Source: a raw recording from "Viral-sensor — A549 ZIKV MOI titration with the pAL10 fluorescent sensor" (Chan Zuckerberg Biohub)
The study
Live A549 human lung adenocarcinoma cells carrying a fluorescent Zika-virus sensor were filmed on a Dragonfly confocal: one uninfected control well and wells given Zika virus at MOI 0.2, 1 or 5, with 16 fields per well. It is part of a viral-sensor timelapse effort pairing label-free phase with a GFP sensor readout.

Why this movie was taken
It is one field of the MOI 1 well (05), not chosen for what it shows; fields of one well may overlap. Left panel: pAL10 fluorescence (white). Right panel: label-free phase of the same field, one plane. From general knowledge, not the record, such flavivirus sensors are anchored in the endoplasmic reticulum and move to the nucleus once cut by the viral protease. 100 frames, 30 min apart, 0 to 49.5 h after the first frame; time since infection is not recorded. 0.412 µm per pixel. Fluorescence is a projection that may not span the cells' whole depth, with fixed contrast and gamma 0.7; the brightest parts can saturate. No bleaching, drift or focus correction.

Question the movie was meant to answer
Does the sensor's location or brightness, or the cells' appearance, change over time at this virus dose, and in which cells?

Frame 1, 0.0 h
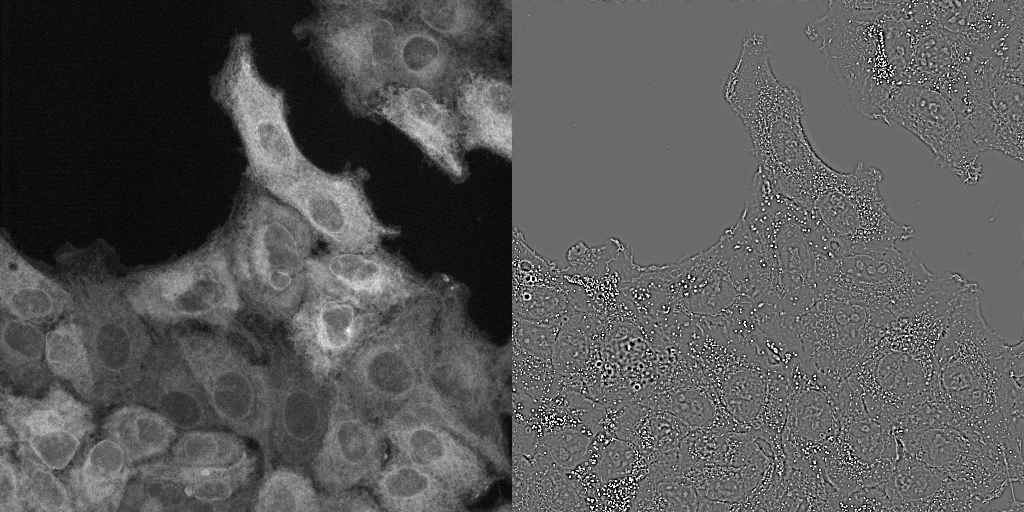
These A549 cells, a lung carcinoma line of alveolar epithelial origin, carry the pAL10 sensor, and at this moment the sensor is still held in the endoplasmic reticulum. Its signal forms a fine cytoplasmic mesh and a sharp rim around each nucleus, as expected because the outer nuclear membrane is continuous with the ER, while the nuclear interiors stay darker. Zika translates its polyprotein at the ER and remodels that membrane into replication sites. In sensors of this kind, the viral NS2B-NS3 protease cuts the anchor, freeing the fluorescent part to enter the nucleus. The experiment therefore asks which cells accumulate active protease, when, and what becomes of them. At MOI 1, random uptake would be expected to leave roughly a third of cells without an initial infectious particle, so responses should be staggered.

No cell here shows convincing nuclear accumulation. Sensor level differs severalfold between neighbours, probably reflecting expression, so brightness alone cannot mark infection. The cells look viable: they are spread and adherent, with visible nucleoli, and those bordering the open gap extend ruffled or pointed protrusions. Some contain dense granules or vacuoles, perhaps lipid droplets or endosomes, and a few nuclei are folded or lobed, which is common in this cancer line. Virus may already be inside, but there is no visible protease readout yet.

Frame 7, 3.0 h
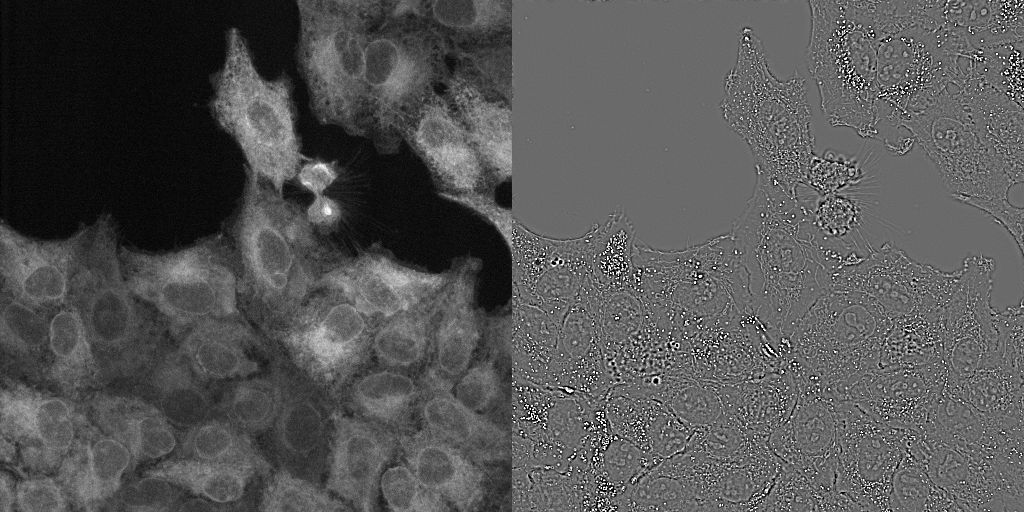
The monolayer is still proliferating, and mitosis rather than infection accounts for the most dramatic changes in the sensor. The bright cell at the gap edge keeps an intact nuclear rim until 2.0 h. By 2.5 h the rim is gone and irregular dark patches, probably condensed chromosomes excluding the ER-bound sensor, sit mid-cell. At 3.0 h two rounded daughters are joined by a narrow bridge in cytokinesis, with retraction fibres marking where the mother had been attached. Their brightness probably reflects ER packed into compact, thicker bodies, not protease cleavage or new sensor.

Within the sheet, two cells rounded up with similar dark chromatin at 1.5 h; paired rounded bodies followed at 2.0 h, and smaller cells with re-formed nuclear rims were respreading by 2.5 h. Edge cells meanwhile ruffle and shift position.

Interphase nuclei remain dimmer than the surrounding ER, so there is still no convincing protease readout. Division shows these cells remain cycle-competent, but cannot rule out early infection.

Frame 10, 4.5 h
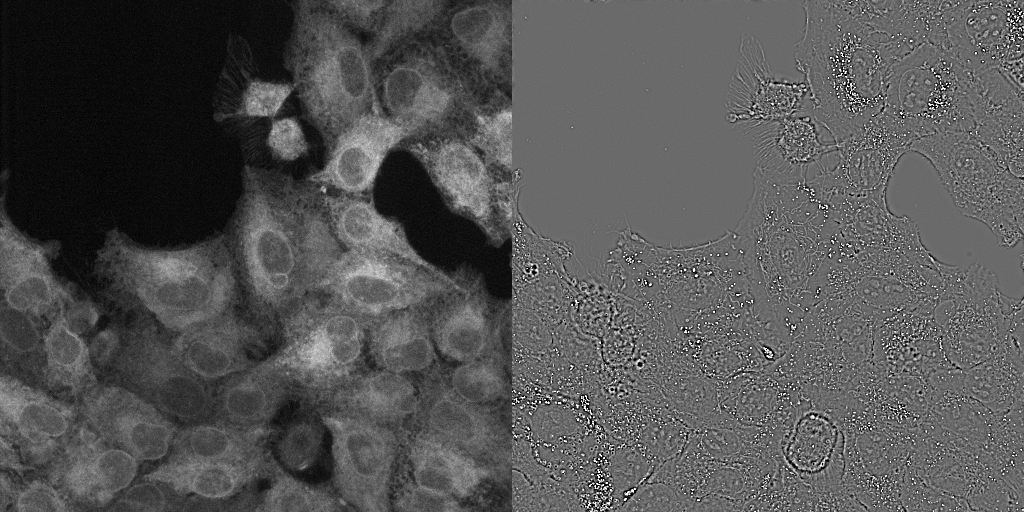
The daughters of the gap-edge division have returned to interphase, while a second round of divisions begins around them. By 3.5 h they are separated and respreading, with sensor appearing to cover their nuclei almost evenly. By 4.0 h a rim surrounds each darker nucleus as the ER-continuous envelope becomes distinct. That brief filled look was therefore probably ER lying over and under the nuclei in thick cells, not cleaved sensor. Their dimming on spreading supports the packing explanation given earlier. The upper daughter now bridges the gap to the neighbouring sheet.

The elongated edge cell still has a nuclear rim at 3.5 h. At 4.0 h irregular dark patches, probably chromosomes, replace it, and by 4.5 h two compact daughters sit among retraction fibres. A dim cell deep in the sheet has rounded up, probably entering mitosis, and another near the left margin appears to have divided.

Interphase nuclei elsewhere remain darker than their ER, so protease activity is still undetected.

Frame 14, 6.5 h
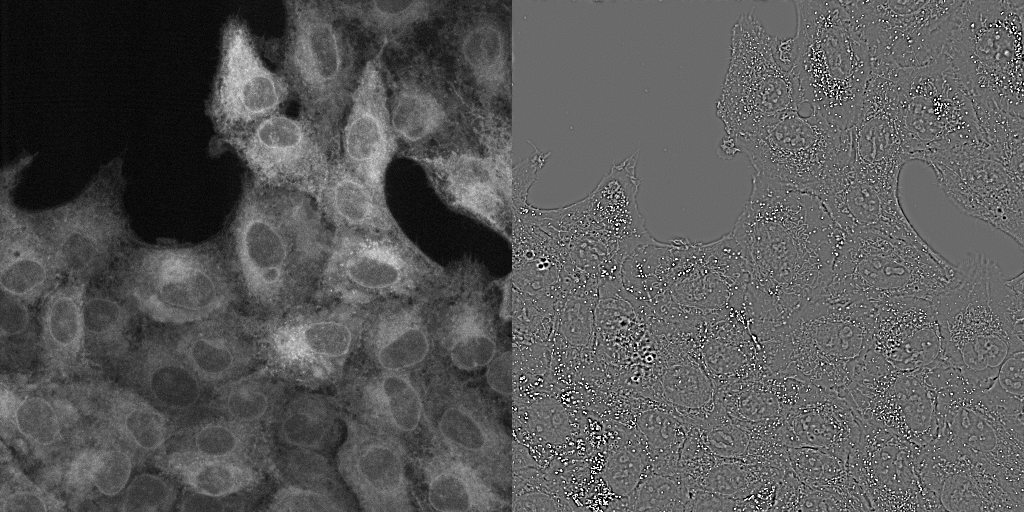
The sheet is completing its second round of divisions and spreading into open space, with protease activity still undetected. The two edge daughters, compact at 4.5 h, are respreading by 5.0 h. Distinct nuclear rims follow by about 5.5 h, and by 6.5 h the cells are broad and joined to neighbours. The rounded cell deep in the sheet has flattened by 5.0 h, leaving two dim nuclei close together, so it was probably in mitosis and divided. At the left margin, edge cells push protrusions into the gap from 5.0 h, leaving a concave free border between them, probably under actomyosin tension.

One interphase cell carries a small rimmed body beside its nucleus throughout, probably a micronucleus or nuclear bleb enclosed by ER-continuous membrane. Two cells concentrate sensor beside the nucleus, one with bright puncta more evident by 6.5 h. Virus-driven ER remodelling is possible, but locally dense or thick ER would look the same, and both nuclei remain dark.

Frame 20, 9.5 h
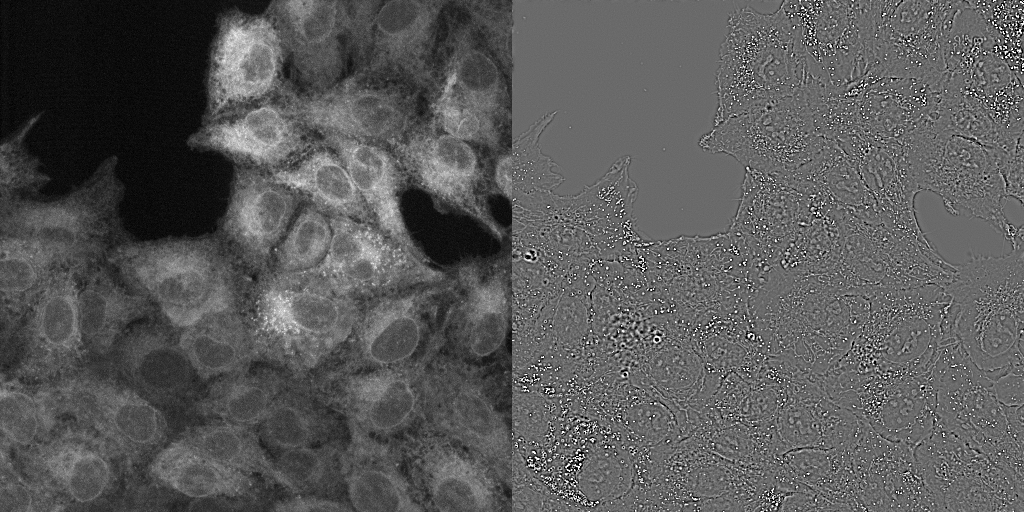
The micronucleated cell enters and completes mitosis. At 8.0 h its nuclear rim has faded around a dark area that still has the small lobe, and by 8.5 h it has rounded up, leaving radiating retraction fibres. Two daughters sit side by side at 9.0 h and are respreading with nuclear rims by 9.5 h, so the extra body did not stop division; its fate cannot be followed.

The two cells with perinuclear sensor now change steadily. Puncta multiply and brighten in both, and near the smaller gap the cell's nuclear outline becomes irregular by 9.5 h, with a small dark area beside a paler rounded zone. ER or another organelle may be indenting or overlapping the nucleus. Virus-driven ER remodelling is now more plausible, but sensor aggregation or ER turnover in lysosomes could look similar. Neither nucleus has filled with sensor, so cleavage remains undetected.

Neighbouring cells keep migrating: one long tail retracts, and the smaller gap narrows.

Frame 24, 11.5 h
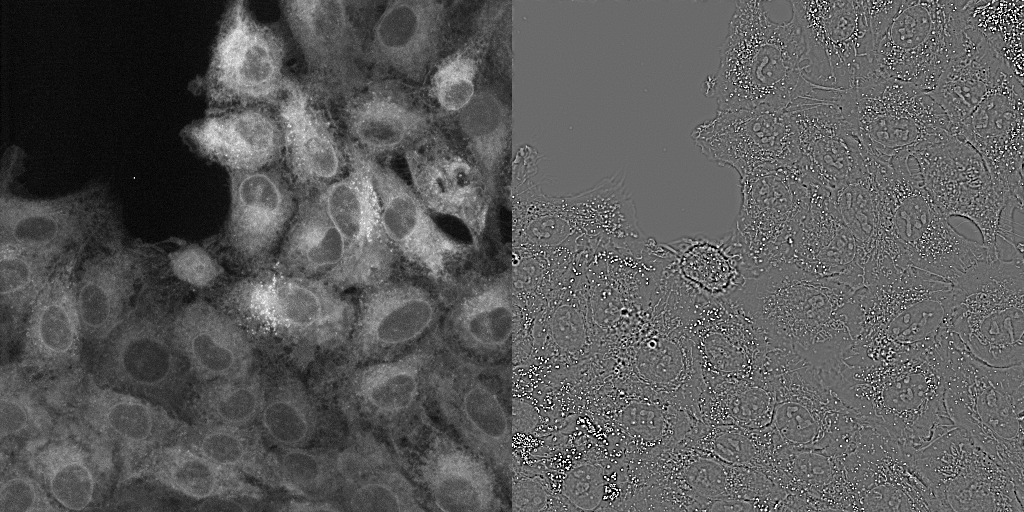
The sheet keeps dividing and closing its open spaces, and one cell may be giving the first hint of a protease readout. In a dim cell near the right margin, the nucleus loses its rim between 10.5 and 11.5 h and its signal rises by about a third, although it stays darker than its cytoplasm. Cleaved sensor may be entering, but one rise this small is not yet convincing.

Beside the smaller gap, one cell keeps its nuclear rim until 11.0 h; by 11.5 h irregular dark patches, probably condensed chromosomes, have replaced it. At the large gap's edge, a broad cell contracts at 11.0 h and is a compact sphere on retraction fibres by 11.5 h. Mitotic rounding is likely, but without visible chromosomes or daughters, death remains possible. The smaller gap shrinks to a slit as neighbours spread into it.

In the punctate cell near that gap, the small dark area fades by 10.5–11.0 h and the nucleus regains a smooth oval rim. The indentation I described was therefore transient, perhaps a passing vacuole, which weakens the case for progressive viral remodelling. Its puncta persist, now lining one side of the nucleus.

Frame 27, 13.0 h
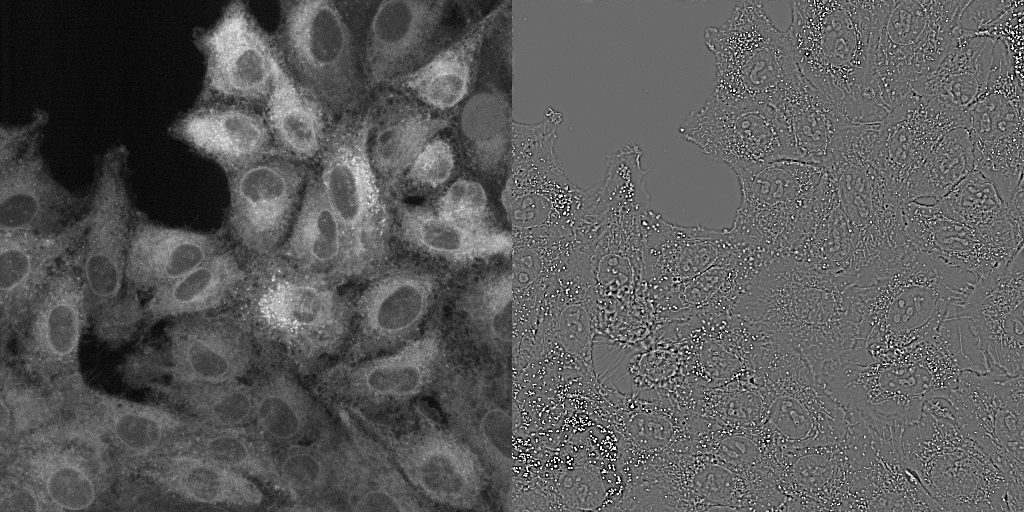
The sensor gives its first convincing protease readout, in the dim cell near the right margin. Its rimless nucleus brightens steadily from 12.0 h, turns even, and nearly matches its cytoplasm by 13.0 h, where it was only half as bright at 10.5 h. The cell stays spread, so ER packing during mitosis is unlikely; cleaved sensor is probably entering an intact nucleus.

The rest of the sheet is still dividing. The edge sphere was in mitosis, not dying: two daughters lie side by side at 12.0 h, spread at 12.5 h, and have distinct nuclear rims by 13.0 h. The cell with condensed chromosomes has become two small round daughters by 12.0 h. Rounding briefly widens the smaller gap before their respreading nearly closes it. Lower in the sheet, a dim cell with a large nucleus shows dark, chromosome-like patches at 12.5 h and has pulled inward by 13.0 h, leaving fine fibres and a new opening; mitotic rounding is the likeliest cause.

The lower punctate cell loses its smooth nuclear outline after 11.5 h, and by 13.0 h its nucleus looks smaller, with lines across it. Viral ER remodelling, mechanical distortion or early mitosis are possible. The upper punctate cell keeps a smooth, dark nucleus, and neither shows cleavage.

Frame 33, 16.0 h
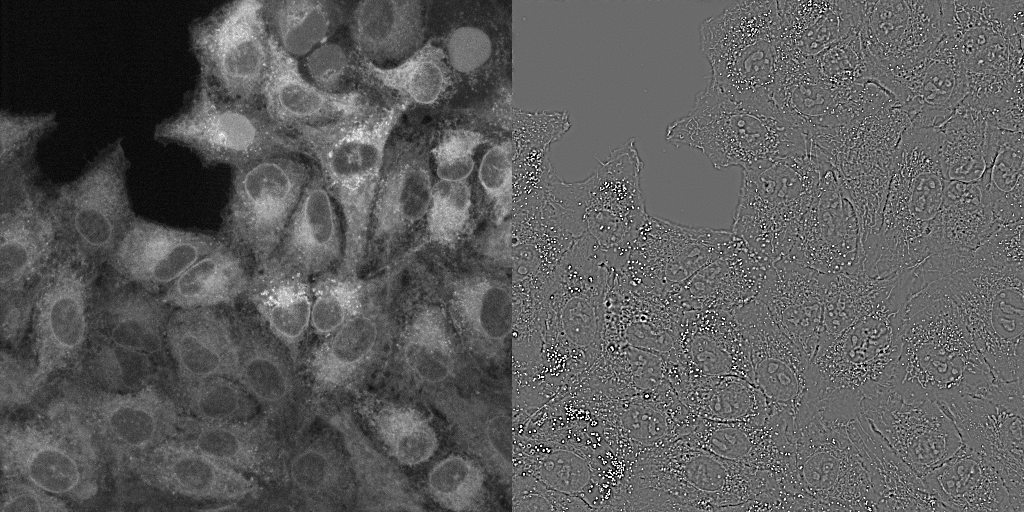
Protease activity now registers in several cells, and in two of them it appears straight after mitosis. At the upper edge of the field, a cell with a dark, rimmed nucleus and a dense perinuclear sensor mass condenses its chromosomes at 14.0–14.5 h and splits by 15.0 h. By 15.5–16.0 h both daughters have even, rimless nuclei. ER packing briefly pales many post-mitotic nuclei here, but the evenness and missing rims favour cleaved sensor, so an infected mother probably passed active protease to both.

In the bright, pointed cell at the large gap's edge, the nucleus is still darker than the ER at 13.0 h, turns pale by about 15.0 h and is evenly filled by 16.0 h, without any rounding. The responder near the right margin overtakes its cytoplasm from about 13.5 h and keeps brightening.

The lower punctate cell rounds up at 14.5 h and divides by 15.0 h. Both daughters inherit puncta and regain rims around dark nuclei, so its earlier nuclear distortion was probably early mitosis. The upper punctate cell's nucleus darkens irregularly at 16.0 h, probably also entering mitosis. Two dim nuclei beside the closed lower opening confirm division rather than injury there.

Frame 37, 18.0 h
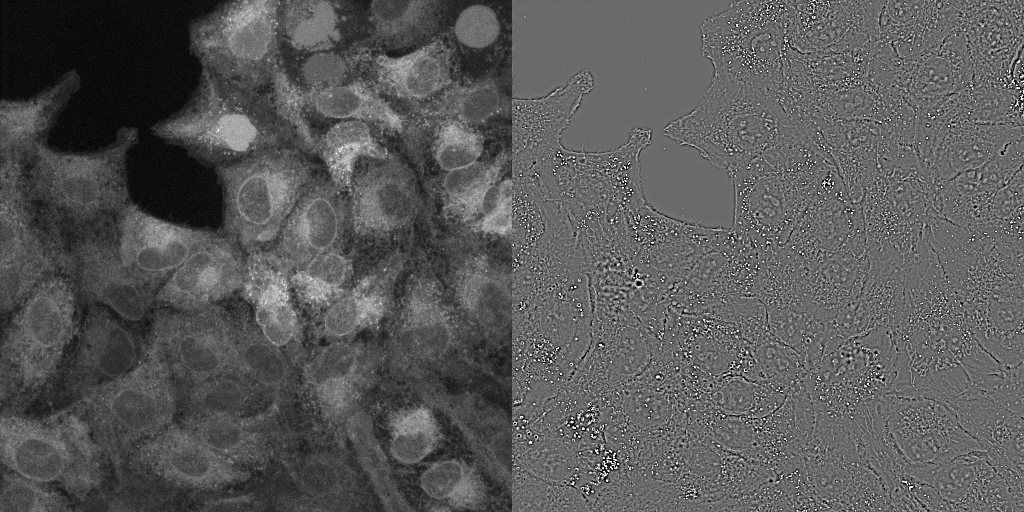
The protease readout is strengthening and spreading, while the sheet still divides. In the gap-edge cell, the sensor-filled nucleus brightens further and develops a scalloped outline, consistent with continued cleavage and early nuclear distortion, though the cell stays attached. The two sister cells at the upper edge now diverge: the upper sister's nucleus brightens through 17.0–17.5 h and is lobed by 18.0 h, while the lower one stays dimmer, smooth and rimless. Sisters that probably inherited similar infections can thus differ in how much cleaved sensor they hold or how their nuclei deform. The responder near the right margin keeps a large round nucleus while its cytoplasm empties to scattered puncta, as expected if cleavage drains the ER-bound pool.

The upper punctate cell was indeed in mitosis: it contracts at 16.5 h, and its two puncta-bearing daughters move apart and regain nuclear rims by 18.0 h.

Several cells beside the gap now gather sensor into dense masses that press against or overlap their nuclei. Zika is known to concentrate ER beside the nucleus in this way [PMC10754076], but with their nuclei otherwise dark, thick ER remains possible.

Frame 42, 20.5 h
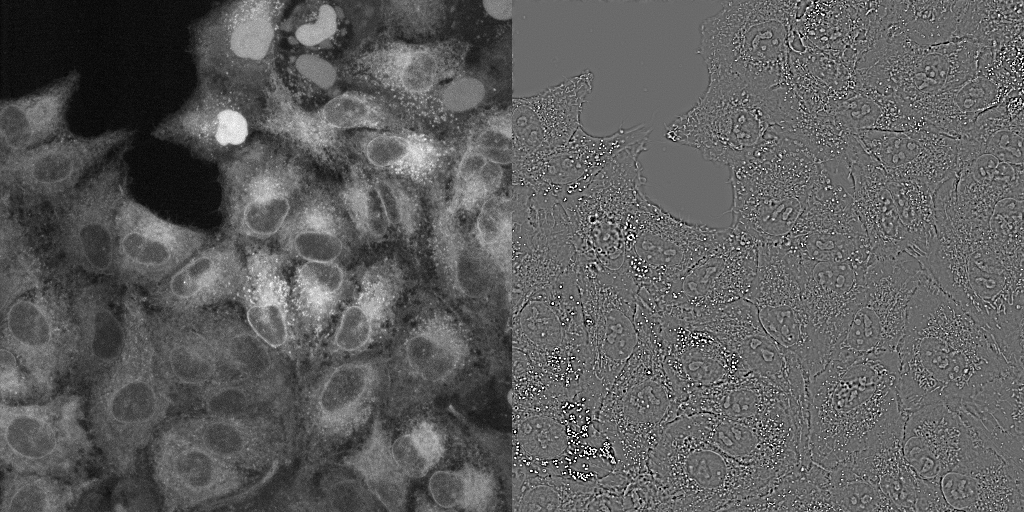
Protease activity now registers in more cells while the rest of the sheet keeps cycling. In the cell at the upper gap edge, the nucleus is evenly filled by about 18.5 h and keeps brightening as its cytoplasm fades to puncta. In a second cell near the right margin, the oval nucleus overtakes its surroundings at about 19.0 h and is more than half again as bright as them by 20.5 h. The earlier gap-edge responder brightens further as its nucleus becomes more compact and lobed, and the topmost responder's nucleus is now kidney-shaped; both cells remain attached. Several responders show low cytoplasmic signal with scattered puncta, consistent with cleavage draining the ER-bound pool. The topmost pair are sisters, so shared infected mothers explain part of the clustering; local spread or chance may explain the rest.

A broad cell within the sheet rounds up with dark chromosome-like patches at 19.0 h; two daughters appear by 19.5 h and are respreading around dark, rimmed nuclei by 20.5 h.

The strongly punctate cells still exclude sensor from their nuclei, so puncta alone are a poor guide to protease activity.

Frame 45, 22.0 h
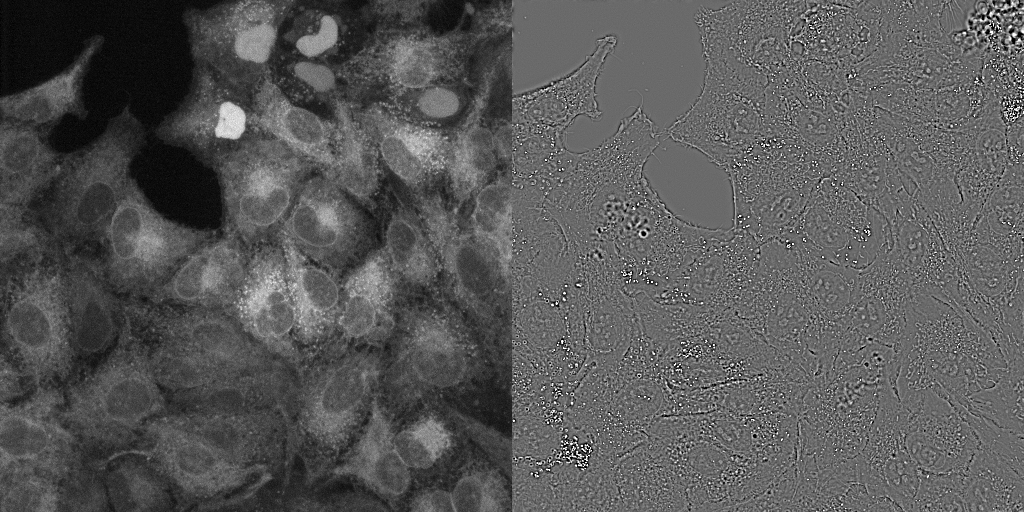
The first cell to show protease activity now dies. At the upper right corner, the responder that filled from about 11 h keeps a filled nucleus at 21.5 h, but large blebs have formed along its edge in phase. By 22.0 h its nuclear signal is gone, and a dark opening with fine retraction fibres flanks a granular, refractile clump where it lay. Blebbing followed by loss of the whole soluble pool within 30 min fits death with membrane rupture, some 10 to 11 h after the first nuclear rise. The virus is the likely cause, though nothing here reports it directly.

The other responders stay attached while their nuclei change shape: the gap-edge nucleus becomes more angular and notched, the upper-edge nucleus brightens, and the topmost one stays kidney-shaped.

Two non-responding cells beside the smaller gap have compact perinuclear sensor masses that now clearly indent their nuclei into bean shapes. This strengthens the case for organelle crowding, possibly viral ER remodelling, but the nuclei remain rimmed and largely unfilled. One punctate daughter's nucleus becomes lobed, without filling.

Two closely apposed nuclei, probably sisters, separate by 21.0 h; one carries a small rimmed body resembling a micronucleus.

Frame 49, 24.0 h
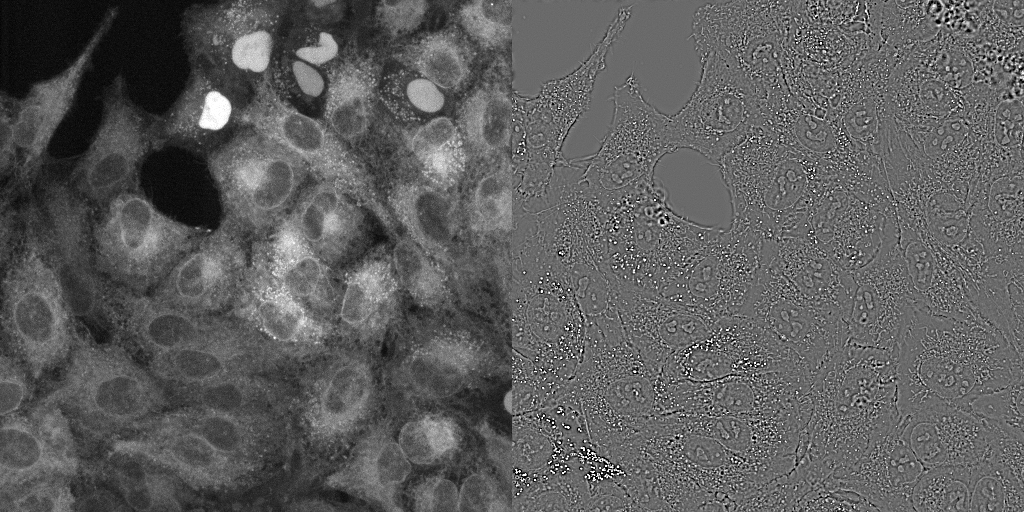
The protease readout deepens in established responders rather than appearing in new cells within the sheet. In the oval-nucleus cell to the right of this cluster, the nucleus grows brighter by 24.0 h while the surrounding cytoplasm stays dark apart from scattered puncta. This fits continued cleavage draining the ER-bound pool, with the puncta perhaps being sensor held in vesicles or lysosomes. The topmost nucleus remains deeply bent, and the one beneath it narrows to a point, yet their cells stay attached. Part of another filled nucleus comes into view at the right margin from 22.5 h, probably by migration.

Just below the oval-nucleus responder, a bright, punctate cell's nucleus becomes increasingly indented by its dense sensor mass. The central cell's nucleus also narrows and creases around its mass. Both keep rims and remain largely unfilled, so crowding still does not predict cleavage.

Neighbours cover the upper-right opening, and a gap-edge cell stretches farther into open space, showing that motility persists.

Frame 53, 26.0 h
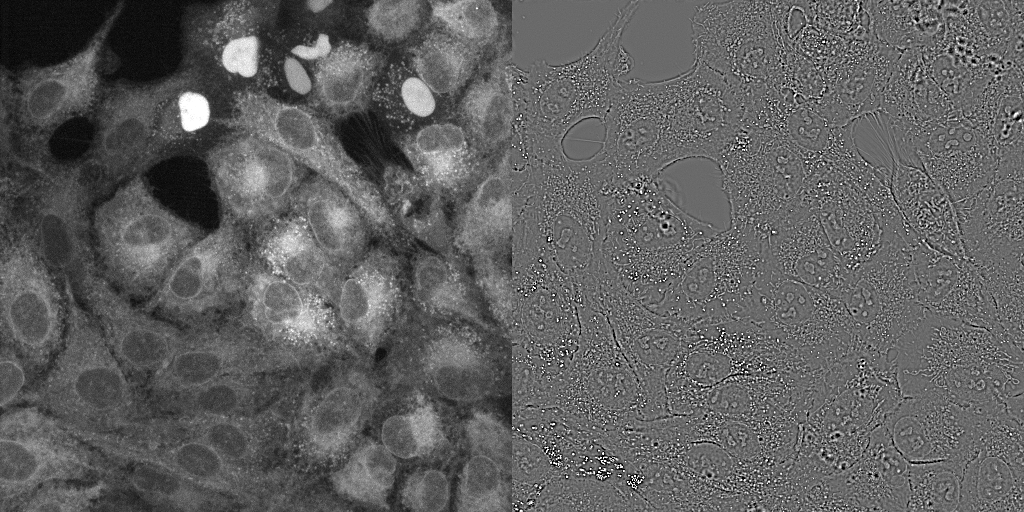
The infected-cell readout holds steady while uninvolved neighbours keep remodelling the sheet. No new nucleus convincingly fills with sensor. Established responders stay filled and attached, and the topmost nucleus becomes thinner and more hooked.

The sharpest event is in a dim cell to the right of the long spindle-shaped cell. It is spread around a dark nucleus at 25.5 h, then contracts by 26.0 h into a narrow, mottled body, leaving a fan of retraction fibres across the space it covered. Mitotic rounding is possible, but the body is not a clean sphere and no chromosomes are clear, so detachment or death remains open. It showed no protease readout beforehand.

In the cells with dense sensor masses, nuclear outlines fluctuate, and the central one again looks smoothly oval at 26.0 h. The indentation I took as growing is therefore at least partly reversible or overlap.

At the large gap, neighbouring cells join across its inlet by 25.0 h, enclosing a hole that then shrinks.

